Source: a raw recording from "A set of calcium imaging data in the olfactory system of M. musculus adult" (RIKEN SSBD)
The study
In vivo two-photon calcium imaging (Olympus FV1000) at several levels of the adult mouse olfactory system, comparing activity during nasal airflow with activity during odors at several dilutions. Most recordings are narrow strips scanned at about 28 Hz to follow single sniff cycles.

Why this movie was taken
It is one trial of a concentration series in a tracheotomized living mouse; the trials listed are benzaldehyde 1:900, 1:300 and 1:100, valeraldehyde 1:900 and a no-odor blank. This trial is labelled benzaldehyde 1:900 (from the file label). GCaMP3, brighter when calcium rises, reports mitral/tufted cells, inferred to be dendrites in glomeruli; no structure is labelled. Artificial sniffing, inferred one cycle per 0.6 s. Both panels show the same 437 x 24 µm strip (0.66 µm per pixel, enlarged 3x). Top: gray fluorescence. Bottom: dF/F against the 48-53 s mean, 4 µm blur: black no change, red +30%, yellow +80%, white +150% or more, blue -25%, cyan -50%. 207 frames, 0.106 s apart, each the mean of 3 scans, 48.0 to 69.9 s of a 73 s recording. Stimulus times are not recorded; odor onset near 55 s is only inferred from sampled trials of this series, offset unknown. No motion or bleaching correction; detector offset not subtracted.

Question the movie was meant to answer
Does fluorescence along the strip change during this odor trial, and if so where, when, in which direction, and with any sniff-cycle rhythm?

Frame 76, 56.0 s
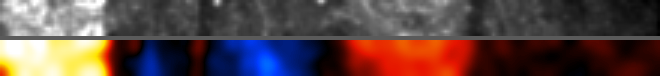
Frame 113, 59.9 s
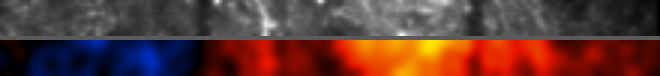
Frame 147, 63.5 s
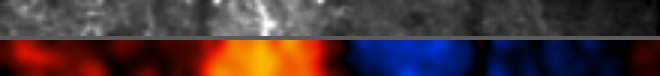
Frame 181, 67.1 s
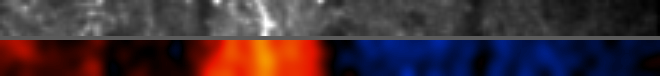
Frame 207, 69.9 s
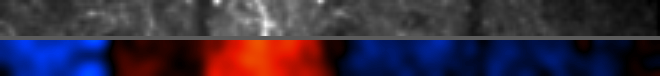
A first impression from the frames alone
The strip ends as a sign-inverted copy of its own odor response. Seen: at 56.0-56.7 s the signs along the strip are strongly up, down, down, up, up. At 69.9 s they are down, slightly up, up, down, down, across the same borders. Four of five territories are already inverted by about 63.0-63.6 s, and the first responder joins only at about 69.3 s. Both maps share one baseline, so baseline noise would make them agree, not oppose. Inference: this resembles a negative afterimage, with driven glomeruli left below their tonic level and suppressed ones above it. Adapted sensory drive plus reduced lateral inhibition could produce it. Amplitudes are not mirrored: the process territory overshoots far more than it was suppressed.

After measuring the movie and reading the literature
After the odor, most responses flip, but unevenly
After a roughly 6-second smell, 12 of 15 measurable responses in four odor trials end with the opposite sign, but at different times in different regions and with exceptions, and this kind of inverted aftereffect has already been published in mice.

What cannot be tested comes first: there is no odor trace, no sensory-neuron signal, no inhibition block and only one trial per condition in one mouse. Causes are therefore inferred throughout, and dose is confounded with file order.

The question was whether this strip ends as a negative of its own odor response. The recovered dF/F agrees with the gray fluorescence. Counting territories with clear early and late changes, 9 of 15 in four odor trials are inverted at 66-68 s and 12 of 15 at 69.2-70 s; two keep their sign and one is near zero at the end. Every testable territory is inverted in only one trial of four, the main one, and only in its last second. There the first responder (A) faded below baseline during odor, stayed positive for six seconds afterwards, and dipped at the end; the process territory (C) turned positive during odor. The blank drifts by up to 15%, and its correlation or projection can also be negative, so those scores alone prove little. Better evidence is the loss of sniff rhythm in the 85 µm territory (D) after odor, from 3.4-6.0% to 0.2-1.0% in three trials and 1.9% late in the fourth, against 6.4-8.0% in the blank. It suggests silenced tonic activity.

Processing is an unlikely source: both panels give the same times and lateral shift is at most 0.2 µm. Fine texture is stable in the blank but less so in odor trials (0.80-0.97), so a small focus change is not excluded.

Lateral release does not suffice for C. It was suppressed in 4 of 4 odor trials but overshot in 3 of 4; valeraldehyde, with the deepest suppression, left 0%. A different odor could release different inhibition, so this weakens rather than closes that account.

The doses add a lead. At 1:900, 1:300 and 1:100, the dim territory (E) re-fires with centroid 61.8, 63.2 and 65.4 s, D falls below zero at 61.6, 62.4 and 67.0 s, and A recovers at 61.9 s, 68.0 s and not by the end. The order survives all nine sub-regions and thresholds tried, but that is still three trials. A broader idea, that the strip replays its weaker-dose states, mostly failed.

Inverted post-odor maps in mouse mitral/tufted glomeruli are published (PMC13066794), without a dose series. Rebound (PMC3578271) and non-monotonic dose responses (PMC11908152) are known too. The source paper could not be read. This is a new case of a known kind, with the dose-ordered timing as an untested lead.

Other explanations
1. One global negative afterimage (first reader), about 15%. For: Val900 cosine -0.8 to -0.9. Against: complete in 1 of 4 trials and only for ~1 s; A and C change sign during the odor in Bz900; 3 of 15 territory-trials keep their sign at 64-66 s.

2. Release from lateral inhibition as the sufficient cause of C's overshoot, about 10%. For: A falls as C rises during odor (r -0.94 to -0.97), though two slow monotonic traces correlate easily. Against: 1 of 4 odor trials contradicts it: valeraldehyde suppresses C more and longer (-19%; -16.6% over the odor) with 0.1% at 62-64 s. Val900 is a different odor and its A is hardly driven, so release of A-specific inhibition remains possible.

3. Focus, drift, bleaching or display, under 5% as full cause. Against: shift at most 0.2 µm, opposite signs side by side, blank texture stable (0.98-0.99). Not excluded: small axial changes in odor trials (texture down to 0.80).

4. Spontaneous fluctuation: about 30% for A's last-second dip in Bz900, about 60% for B, about 10% for D's undershoot judged by level (less given its lost rhythm), under 2% for C.

5. Valve or airflow effect. The blank shows A +15% and brief C +25% near 55.4 s, so part of onset may be flow or residual odor.

6. Trial order rather than dose for the timing shift, about 25%.

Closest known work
Nearest: PMC13066794 (opened, passages read), iScience 2026. Same: mouse mitral/tufted glomerular dendrites, two-photon, 5-s odors; ON and OFF vectors anticorrelated (median angle 123.8°, n=28), ON responders suppressed afterwards and suppressed ones rebounding; called inverted afterimages. Differs: hundreds of glomeruli, fixed doses, other indicator and odors. It says concentration scaling is untested. Left as new here: only the later re-firing or recovery at stronger benzaldehyde, 1 trial at each of 3 doses, and one suppressed territory with odor-dependent overshoot (3 of 3 Bz, 0 of 1 Val).

PMC3578271 (opened): juxtaglomerular offset cells; post-odor rebound in 4 of 7 inhibited neurons.

PMC11908152 (opened): mitral/tufted glomeruli with non-monotonic dose responses, as E shows.

PMC3610170 (opened): apparent offset responses can come from sniff bursts in awake mice.

Patterson et al. 2013 PNAS (cited in a check, not opened): odor afterimage. PMC5457525 and PMC6397952 (abstracts only): insect ON/OFF ensembles; cells for concentration decrements.

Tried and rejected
Whole-strip replay of weaker-dose states: mostly failed. Absolute gray levels across trials: gaps and edge also dim about 0.7-fold, so gain or contrast differs. Pearson r or projection alone as proof: baseline r to -0.83, blank projection to -25%. Odor-specific memory: early maps predict other trials' late maps about as well as their own. Automatic border matching: uninformative; early maps gave one to three steep borders, so 'same borders' was judged only by eye. Dose scaling of undershoot size: absent. Lateral release as sufficient for C: contradicted by Val900.

